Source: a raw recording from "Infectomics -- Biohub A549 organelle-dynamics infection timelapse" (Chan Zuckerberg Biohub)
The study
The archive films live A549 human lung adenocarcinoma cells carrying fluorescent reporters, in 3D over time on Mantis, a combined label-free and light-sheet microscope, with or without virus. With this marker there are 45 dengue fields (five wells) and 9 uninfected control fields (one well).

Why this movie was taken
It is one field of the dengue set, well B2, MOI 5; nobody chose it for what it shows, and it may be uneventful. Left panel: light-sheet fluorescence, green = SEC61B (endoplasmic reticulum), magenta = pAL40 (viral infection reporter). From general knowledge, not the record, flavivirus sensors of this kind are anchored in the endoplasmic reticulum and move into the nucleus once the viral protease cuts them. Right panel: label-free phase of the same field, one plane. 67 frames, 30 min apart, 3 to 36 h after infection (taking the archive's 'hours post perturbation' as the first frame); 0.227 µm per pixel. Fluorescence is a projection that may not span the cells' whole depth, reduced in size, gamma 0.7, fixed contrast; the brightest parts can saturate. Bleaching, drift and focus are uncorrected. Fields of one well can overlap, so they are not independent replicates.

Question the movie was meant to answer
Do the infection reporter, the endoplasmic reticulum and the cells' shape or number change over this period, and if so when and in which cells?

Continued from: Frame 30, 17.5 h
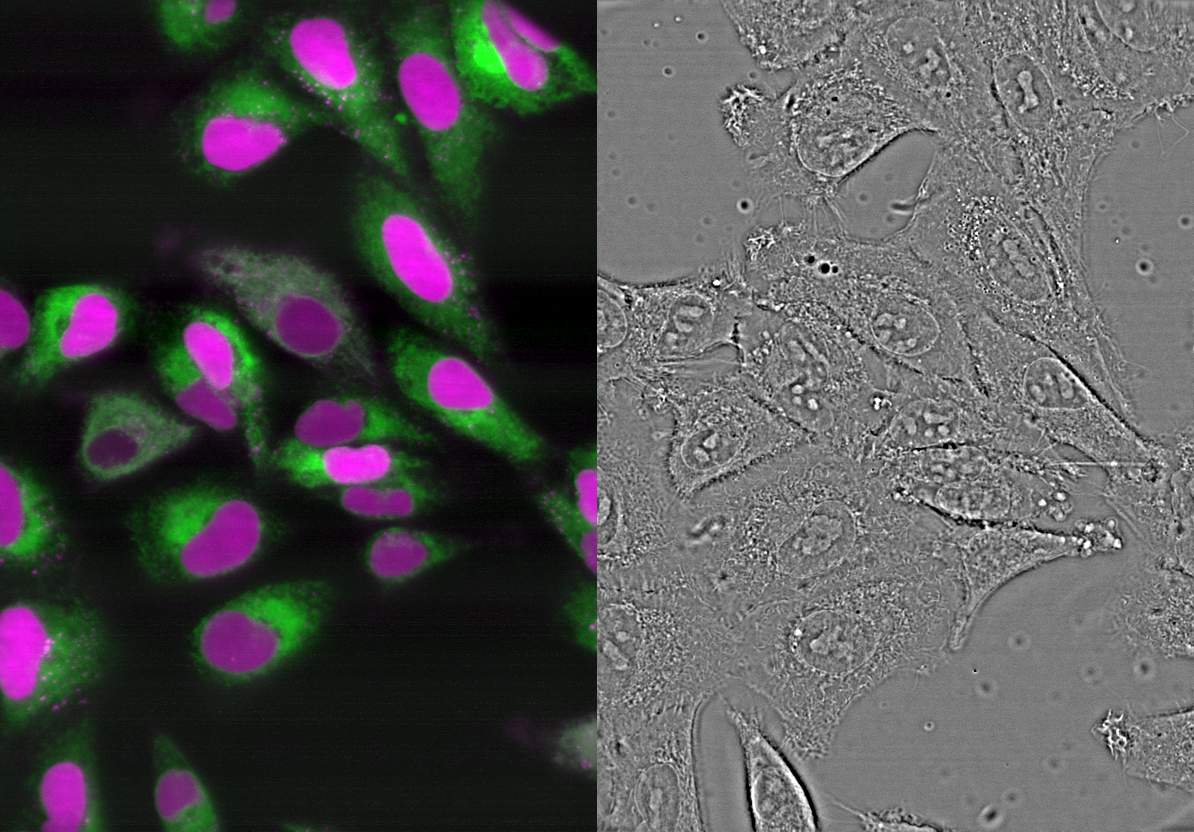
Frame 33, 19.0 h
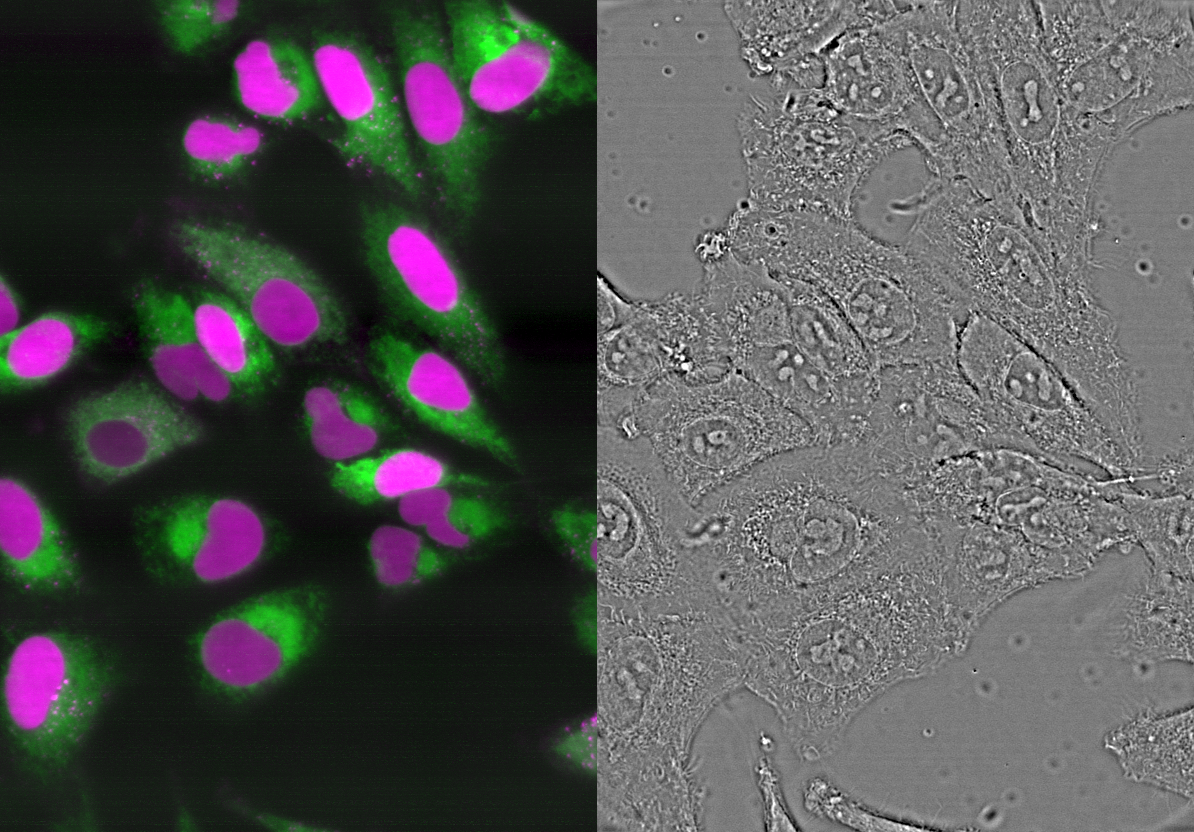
The cell beside the central group, long the clearest non-responder, is now probably cutting its sensor. Its nuclear pAL40 rises at every step and nearly doubles from 17.5 to 19.0 h, while its cytoplasmic pAL40 falls from about 0.7 to 0.4 of the SEC61B signal, all without dividing, so post-mitotic re-import cannot explain it. The angular cell follows more weakly: its nucleus gains about half, but its cytoplasm still holds as much pAL40 as before.

The ruffling upper cell, the topmost responder, divides. By 18.0 h it is round on retraction fibres with pAL40 throughout and SEC61B in patches. Its two daughters at 18.5 h show partly filled nuclei amid cytoplasmic pAL40, and by 19.0 h those nuclei are bright: import caught midway.

The daughters' nuclei are lobed, and the nucleus of one daughter from the central cell's 15.5 h division now folds around dense ER. Crowding or recent mitosis could explain this as readily as infection. No ER collapse appears.

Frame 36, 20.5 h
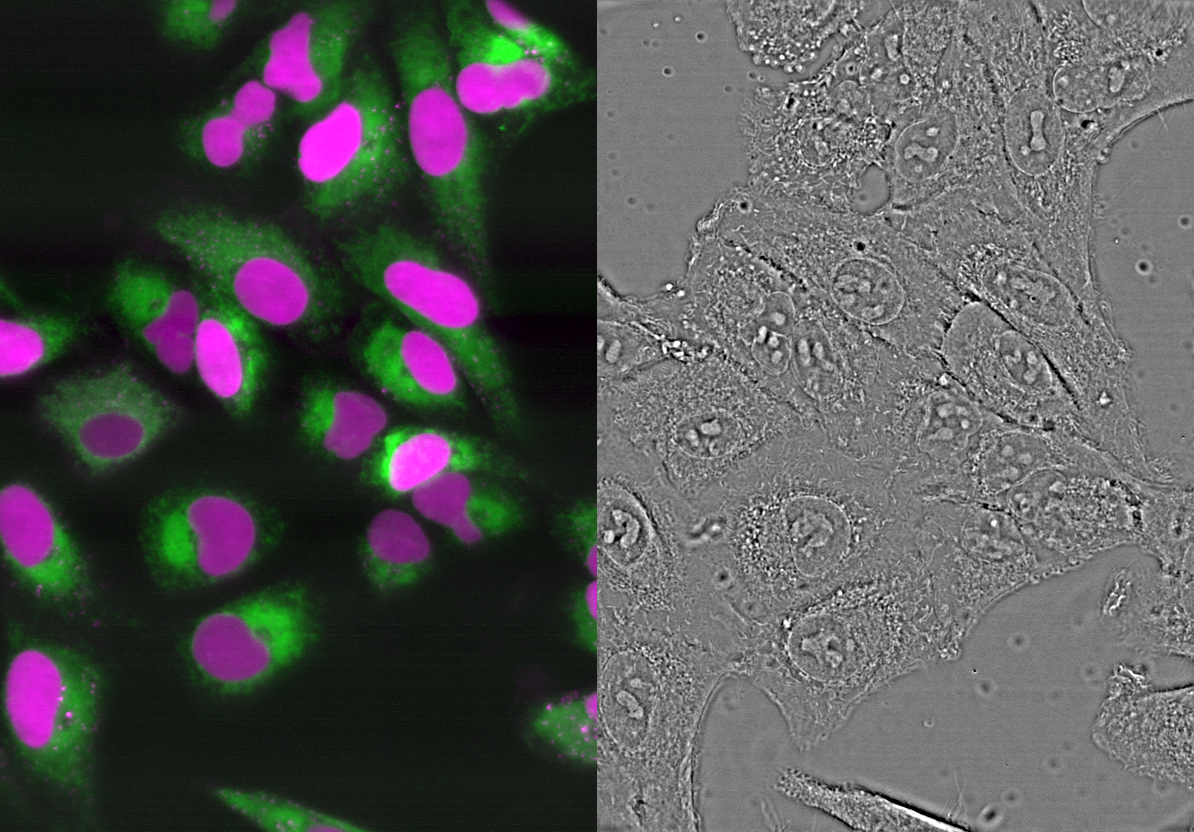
The cell beside the central group now looks like a genuine late responder. Its nuclear pAL40 rises at each step from 19.0 to 20.5 h while its cytoplasm loses diffuse signal and becomes mostly SEC61B with scattered puncta. The nucleus keeps a smooth oval outline and the cell does not divide, so neither nuclear compaction nor post-mitotic refilling explains the gain. A slow release of ER-held sensor by the viral protease fits best. The nearby angular cell lags behind: its nucleus gains by about a third but stays far dimmer, and its cytoplasm only begins to lose pAL40.

No cell clearly divides or dies. The upper sisters keep bright, lobed nuclei, one pinched almost in two without mitotic rounding, so this is one misshapen nucleus rather than a new division. The folded nucleus of the central cell's daughter becomes more compact, whereas the upper-corner cell's nucleus becomes indented beside dense ER. These changes probably reflect crowding and movement. An upper responder slides toward the centre as neighbours nearly close the gap in the sheet, so infection, if present, has not stopped spreading.

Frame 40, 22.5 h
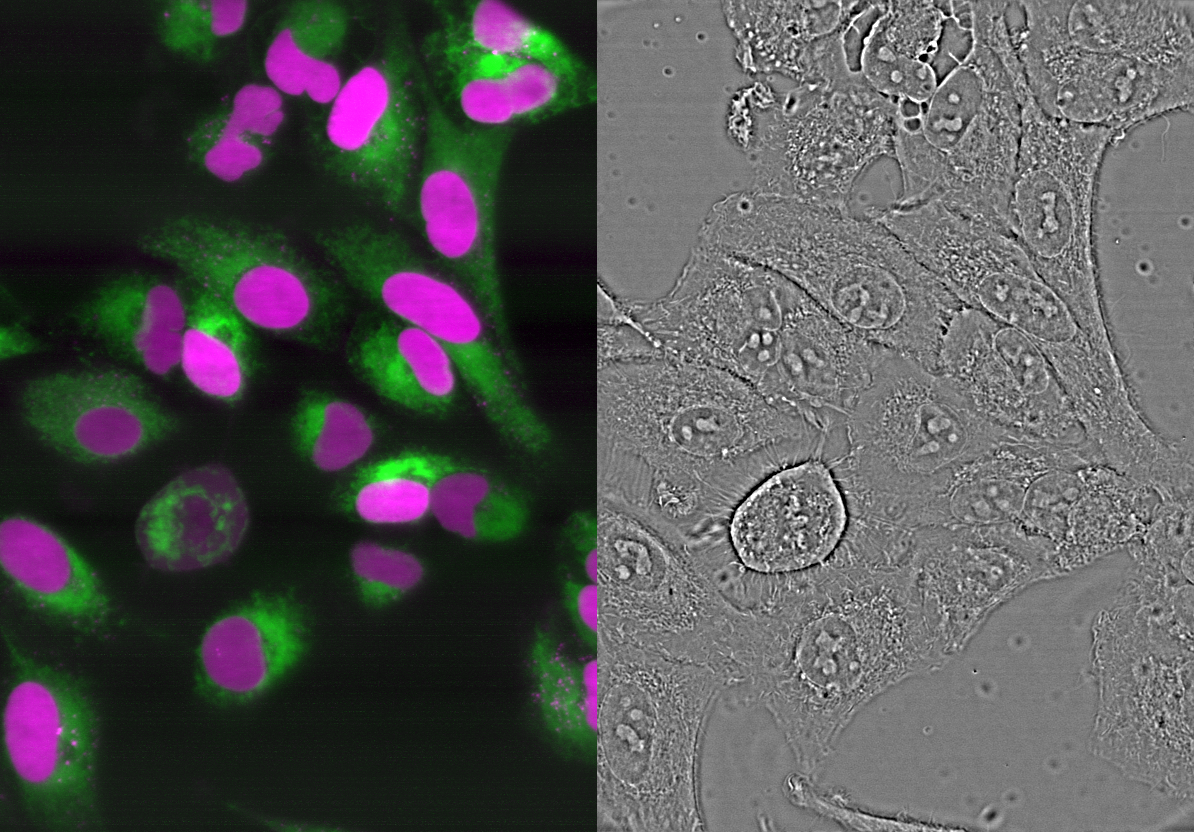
The angular A549 cell, the last clear contrast, now seems to be releasing its sensor too. Its nuclear pAL40 rises gradually from 20.5 to 22.5 h as its cytoplasm shifts from mixed signal toward SEC61B. It does not divide and its nucleus stays oval, so late viral protease cutting is the best reading, though the gain is modest. The cell beside the central group changes little further, as if near a plateau.

Below the angular cell, the one whose nucleus was indented by dense ER enters mitosis. Its nucleus rounds out by 22.0 h. By 22.5 h the cell is a ball on retraction fibres, with dilute pAL40 throughout and SEC61B in patches around a dark centre, so its nuclear envelope has opened but no daughters are visible.

The upper-corner cell's SEC61B forms coarse strands beside its folded nucleus, and clear, sharp-edged spaces open around an upper sister. ER remodelling or vacuolation is possible, but overlap and gaps between cells could look the same.

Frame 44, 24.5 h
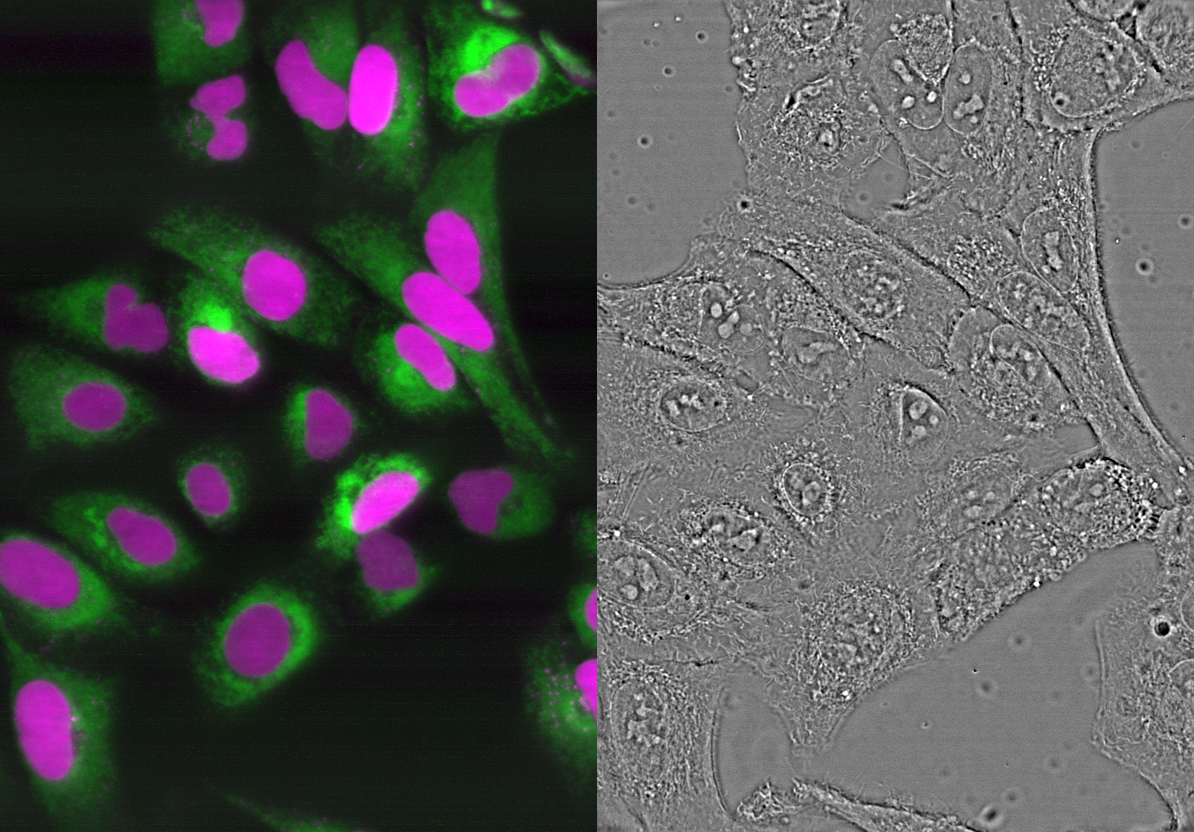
The mitotic cell completes division, so this weakly labelled cell also keeps cycling about a day after infection. By 23.0 h it has elongated, with small pAL40-containing blebs along one side, fitting the cortical blebbing common as cells exit mitosis. By 23.5 h two daughters have refilled nuclei, and they flatten through 24.5 h. One daughter is smaller and has less SEC61B. Since SEC61B was already denser on one side of the mother at 22.5 h, the sisters may have inherited ER unequally, although differences in spreading or depth could add to this.

The angular cell has not stalled: its nuclear pAL40 rises by about another quarter and its cytoplasm keeps losing pAL40 relative to SEC61B, so slow release continues.

The ER now reorganises in two bright-nucleus cells. SEC61B forms an arc of clumps along the nucleus in the one above the lower gap by 23.5 h, and a compact juxtanuclear mass in the one beside the central-left cell by 24.5 h. Viral membranes, ER stress or reporter overexpression could explain it. The clear spaces around the upper sister close by 24.0 h, favouring transient gaps between cells over lasting vacuolation. Cells bordering the lower gap look more granular by 24.5 h, possibly from vesicles or edge retraction, but none dies.

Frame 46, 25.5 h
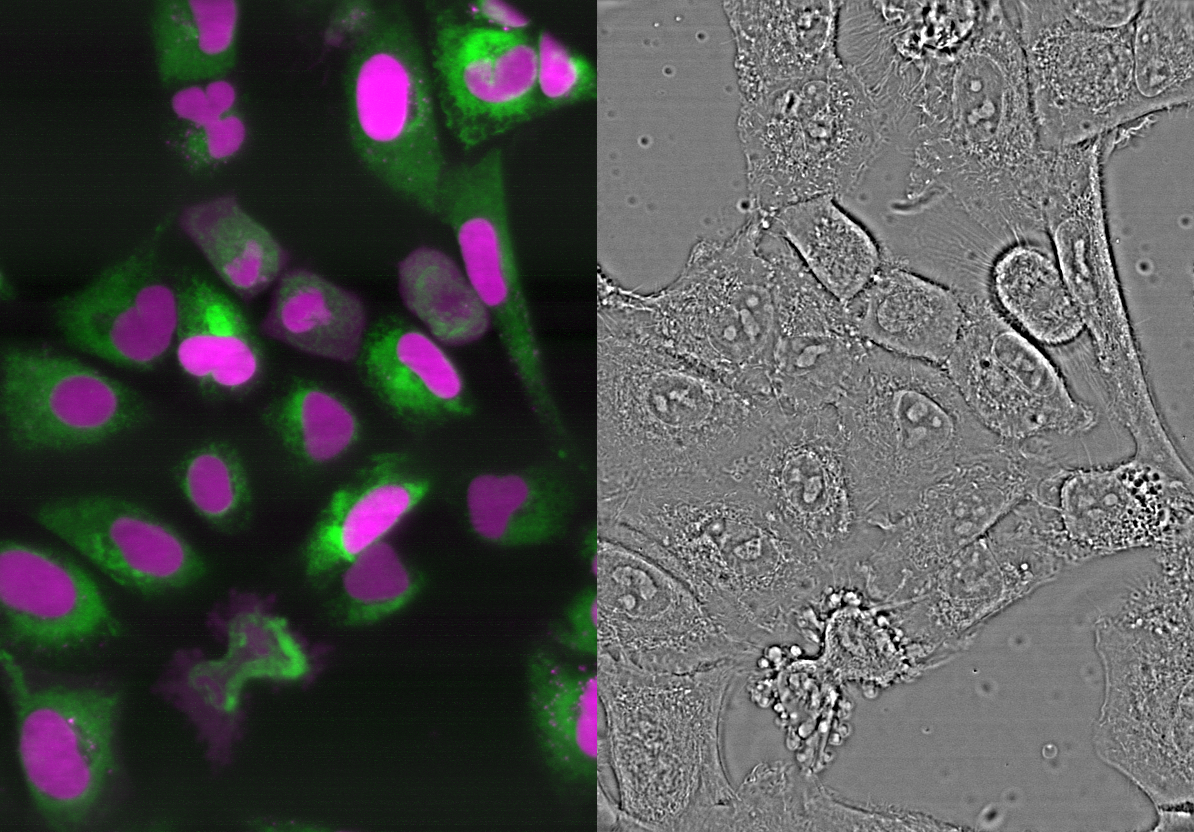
Several A549 cells lose their nuclear boundary almost together, so protease activity, if present, still has not blocked mitotic entry. Three are clear. The upper-central cell has chromosome-free ER strands and dispersed pAL40 at 25.0 h; by 25.5 h it is two daughters whose nuclei are partly refilled. The right-of-centre cell with the elongated nucleus releases pAL40 while still spread, its old nuclear outline traced by SEC61B, then rounds by 25.5 h: envelope opening here precedes rounding. Since pAL40 fills these cells, it is freely diffusible.

The cell beside the lower gap rounds by 25.0 h. At 25.5 h it is pinched like an hourglass and heavily blebbed, with no refilled nuclei, which fits blebbing cytokinesis, though dying cells also bleb.

At the top, the upper sister with the crescent nucleus, a daughter of the topmost responder, collapses within half an hour into a granular, irregular clump on retraction fibres, its nuclear pAL40 gone. Death or mitosis is possible. Round vesicles now crowd one gap-edge cell, so its granularity was not just edge retraction.

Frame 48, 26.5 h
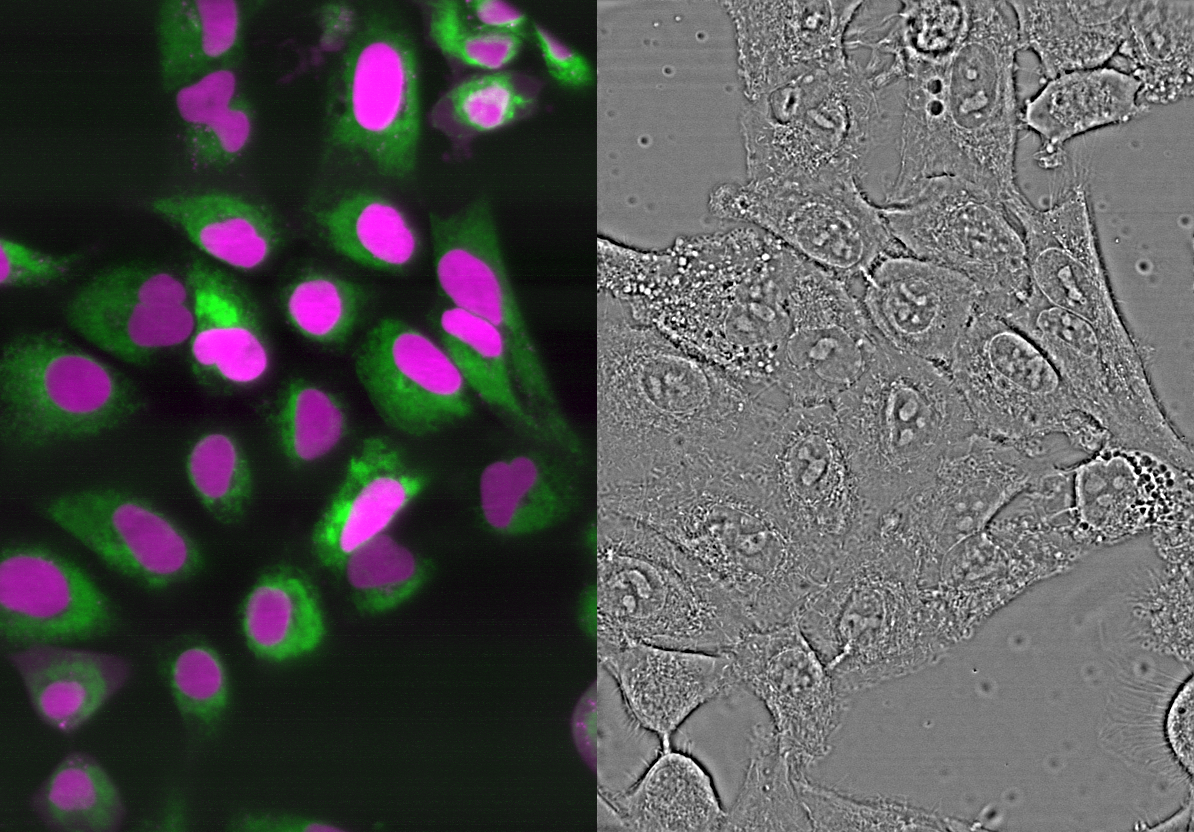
The mitotic burst resolves into successful divisions, so cells with abundant soluble pAL40, including probable responders, still complete cytokinesis. By 26.0 h the right-of-centre round cell is two daughters with bright nuclei, one wedged against its long neighbour, and the upper-central sisters finish refilling. The hourglass cell also gives two flattening daughters with refilled nuclei and no blebs, so its blebbing was cytokinetic, not death.

Two more follow. The upper-corner cell rounds at 26.0 h with pAL40 dispersed and SEC61B patchy, and is two cells by 26.5 h; its earlier coarse ER and folded nucleus therefore did not stop it dividing. The lower-left cell does the same, its daughters still joined by a narrow bridge. A right-edge cell rounds on retraction fibres, probably entering mitosis.

The top clump instead shrinks without regaining nuclear pAL40, which now favours death, cause unknown. Bright vesicles spread beside the central-left cell, possibly carried by a cell entering from the left.

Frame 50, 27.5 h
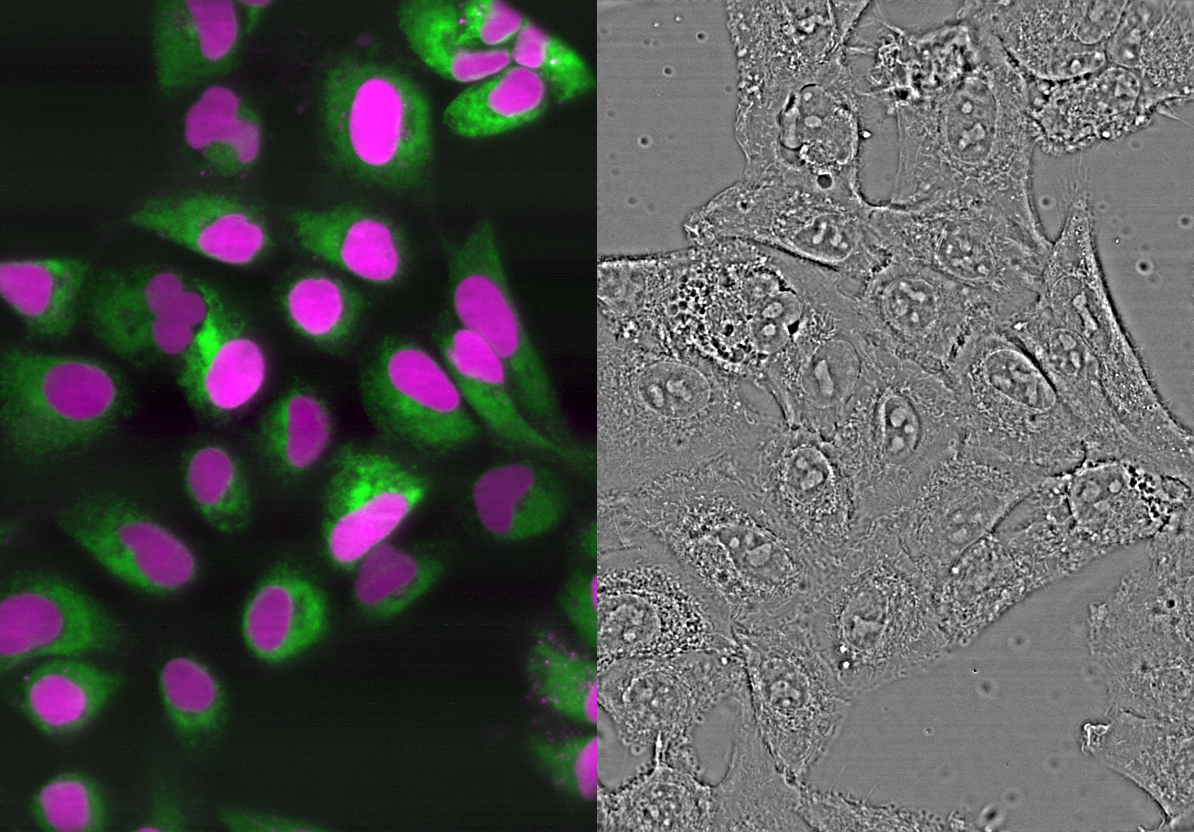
The last dividing cells have finished, and vesicle build-up is now the main change. The upper-corner and lower-left daughters refill their nuclei with pAL40 by 27.0 h and flatten. The right-edge cell appears to divide too, spreading by 27.5 h with pAL40 nuclei at the border and scattered puncta in its cytoplasm. As before, this refilling shows import of soluble pAL40, not new cutting.

The central-left cell gathers its vesicles into a dense cluster beside its nucleus, which becomes three-lobed as SEC61B shows dark holes there. The cell entering from the left has few such vesicles, so the resident cell probably made them, contrary to my last suggestion. Vesicles also ring the upper sister's lobed nucleus and the broad left-edge cell's nucleus, while the gap-edge cell's thin out. Macropinosomes, lipid droplets or swollen endolysosomes could explain them; a viral cause is unproven.

The top clump breaks down into ragged material without nuclear pAL40, strengthening the case for death.

